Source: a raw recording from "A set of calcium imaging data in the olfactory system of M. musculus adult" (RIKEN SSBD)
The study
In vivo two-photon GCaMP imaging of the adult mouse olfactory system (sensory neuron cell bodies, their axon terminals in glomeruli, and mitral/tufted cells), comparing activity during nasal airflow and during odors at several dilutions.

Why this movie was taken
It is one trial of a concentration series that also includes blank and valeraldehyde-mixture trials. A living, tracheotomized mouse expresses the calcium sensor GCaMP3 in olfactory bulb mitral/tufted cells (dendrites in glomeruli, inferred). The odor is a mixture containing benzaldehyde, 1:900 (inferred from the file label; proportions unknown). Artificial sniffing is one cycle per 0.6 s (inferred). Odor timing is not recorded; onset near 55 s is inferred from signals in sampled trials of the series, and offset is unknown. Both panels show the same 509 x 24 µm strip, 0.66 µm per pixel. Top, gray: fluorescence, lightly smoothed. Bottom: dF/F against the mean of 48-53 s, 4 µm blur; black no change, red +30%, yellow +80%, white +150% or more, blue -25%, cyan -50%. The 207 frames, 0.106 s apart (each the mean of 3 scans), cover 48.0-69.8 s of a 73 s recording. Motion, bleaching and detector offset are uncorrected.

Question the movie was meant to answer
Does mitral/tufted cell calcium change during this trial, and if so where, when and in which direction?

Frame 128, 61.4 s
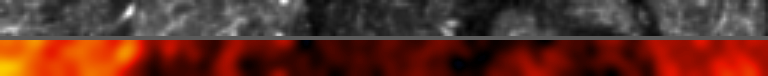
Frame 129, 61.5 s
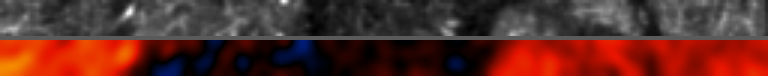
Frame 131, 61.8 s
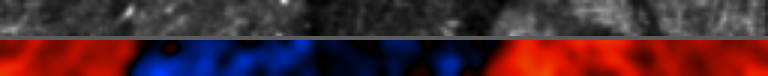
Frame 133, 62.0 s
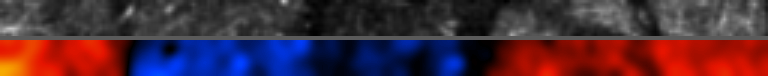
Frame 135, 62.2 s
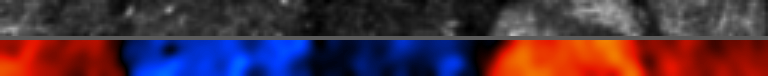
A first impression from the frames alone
After its odor response one glomerulus falls below baseline for about 8 s and almost loses its sniff rhythm, while a neighbour keeps pulsing. Seen: the large glomerulus falls from about +80-85% (60.9 s) to baseline (61.5 s). It then sinks more slowly to about -25% by 63.6 s and is still about -22% at 69.8 s. Its rhythm shrinks from about 7% before odor to 1-2%, and its bright diagonal processes nearly vanish from the gray image, with a faint return near 69.4 s. The pair keeps its full rhythm. The fast fall followed by slow deepening suggests two steps: odor calcium clears, then pre-odor calcium entry is withdrawn. The pair and far-left tufts also responded strongly but show no such undershoot, so a generic after-effect of high dendritic calcium does not explain it. Inference: adaptation of this glomerulus's own sensory axons would remove both tonic level and rhythm. Lasting local inhibition is the alternative. The blank trial lacks the drop.

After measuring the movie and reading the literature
Glomerulus loses most airflow rhythm after an odor
After responding to an odor, one glomerulus in a mouse's smell centre fell below its resting calcium level and lost most of its airflow-driven pulsing for at least 8 seconds, while another glomerulus in the same strip kept pulsing fully; most strong responses in the five movies were not followed by this.

The test that would settle the cause, recording this glomerulus's sensory axons, cannot be run on these movies, and a count across regions goes against a general rule. Of 19 odor responses of at least +15%, 7 were followed by an undershoot and 4 also by loss of over half the rhythm; larger responses left higher levels afterwards (r +0.58). The finding is therefore about one glomerulus, after 2 of its 3 strong responses, in one mouse with one trial per condition.

Mitral and tufted cell dendrites in these glomeruli pulse with artificial sniffing even without odor. After benzaldehyde mixture 1:900, the large left glomerulus rose to +61%, then settled at -26%, its rhythm falling from 6.5% to 1.2% and rising to 2.2% by the end. Noise is about 0.2%. The pair stayed at +33% with its rhythm intact, so airflow had not stopped. There is no matching in-plane shift or black clipping, and the blank lacks the fall. Axial drift was not independently measured.

The first reader inferred two processes from a fast then slower fall. The trace is a single exponential, 0.44 s. Level and rhythm may also be one change: relative to brightness above an assumed floor, the rhythm has not fallen (0.215 to 0.249). After valeraldehyde 1:8100 the glomerulus reaches the same minimum (11.6) from a dimmer start, with its rhythm at the noise. A withdrawn resting drive, with calcium clearing to a floor, fits both (inference).

What withdraws it is open. Adapted or presynaptically inhibited sensory axons fit this glomerulus. Against, valeraldehyde 1:100 excites it strongly and leaves it elevated and pulsing, and the pair loses its rhythm for over 13 s in that trial after a peak of only +12%, no larger than its baseline pulses. Excitation is thus neither sufficient nor necessary. Suppression by the odor itself is a serious rival: benzaldehyde 1:8100 suppresses this glomerulus during odor (-14%), and at 1:900 a short dip precedes the rise. Inhibition by the pair is unlikely: after benzaldehyde 1:8100 the pair stays at +128% while this glomerulus pulses normally.

The nearest paper opened reports glomeruli going from suppressed to excited with concentration; odor adaptation attributed to sensory neurons is also in print. I found no description of post-odor loss of airflow rhythm in one glomerulus, but the search was limited and the likely source, whose Figure 6 or S6 the file name suggests, could not be opened. Axons that lose their rhythm would mean adaptation or presynaptic inhibition; axons that keep it would mean inhibition of the dendrites.

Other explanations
1. Suppression by odor (residual dilute odor, receptor-level inhibition, or other glomeruli) that outlasts excitation, about 35%. For: benzaldehyde 1:8100 suppresses this glomerulus during odor (-14%, rhythm 6.3 to 3.2%) with no excitation; at 1:900 a dip (-16% at 55.6 s) precedes the rise. The pair in both valeraldehyde trials is suppressed without an odor-period mean rise and stays below baseline afterwards, 2 of 2. Against: the low-dose benzaldehyde suppression of this glomerulus is weaker and ends at about odor offset; valeraldehyde 1:8100 shows no dip before the rise.
2. Lateral inhibition specifically from the pair, about 5%. After benzaldehyde 1:8100 the pair stays at +128% while the large glomerulus is at +2% with full rhythm; after valeraldehyde 1:8100 the large one undershoots while the pair is at -12%.
3. Intrinsic calcium after-effect, about 5%. It would have to last 8 s, and 12 of 19 excited responses show no undershoot.
4. Axial drift, bleaching, projection or display, about 5%. The movie is one plane, an excerpt, each frame the mean of three scans. Averaging over 0.106 s can reduce a 0.6 s rhythm only slightly and equally in all windows. Black clipping is absent, registration is stable, and the pair does not fall. Gamma, blur and undisclosed offset affect the percentages, not the direction. The excerpt ends at 69.8 s, so duration and recovery are unknown. Axial drift was not independently measured.

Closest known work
Nearest: PMC11908152 (opened, passages read): mitral/tufted glomeruli can go from suppressed at low to excited at higher concentration. Same: this glomerulus is suppressed at benzaldehyde 1:8100 and excited at 1:900. Left as new: in the passages read, no post-odor undershoot with loss of the airflow rhythm in one glomerulus.
PMC4585128 (opened, passages read): a 30 s odor lowers later glomerular responses for minutes, attributed to sensory-neuron adaptation. Same: glomerulus-level after-effect, GCaMP2 in mitral/tufted cells. Differs: tests later odor responses, not resting airflow rhythm.
PMC3578271 (opened, passages read): odor-inhibited juxtaglomerular cells fall in calcium during odor and usually resume quickly, some with rebound. Differs: interneurons, during odor.
PMC13116878 (opened, passages read): basal glomerular activity depends partly on sensory-neuron firing and airflow, so its loss can lower calcium.
PMC7378796 (opened, passages read): sniff-locked activity without odor.
PMC7335155 (opened, passages read): antagonism in sensory neurons; inhibitory responses noted.
PMC8369031, PMC5719977, PMC4672005, PMC3610170, PMC4219419, PMC8127944 (opened, passages read): adaptation, history or time course; no match in those passages.
Post-stimulus suppression of sensory and mitral cell firing is established knowledge recalled from memory, not tested here.

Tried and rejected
Two-step fall: rejected, a single exponential suffices. A general after-effect of excitation: rejected, 7 of 19 undershoot, 4 of 19 with rhythm loss, and larger responses leave higher levels. Excitation as a necessary trigger of rhythm loss: contradicted by the pair in valeraldehyde 1:100. Lateral inhibition by the pair: contradicted by two trials. Simple dose-dependence: rejected, no undershoot after valeraldehyde 1:100. In-plane drift: at most 0.3 px in this trial. Black clipping as the cause of the flat trace: none. Complete loss of rhythm: in this trial it stays above noise, though after valeraldehyde 1:8100 it reaches the noise. A first dF/F decode overstated the deepest blue and was replaced. Mouse2_5 was not available. Phase comparison was not used: phase is meaningless at the noise level and drifts with the exact sniff frequency.

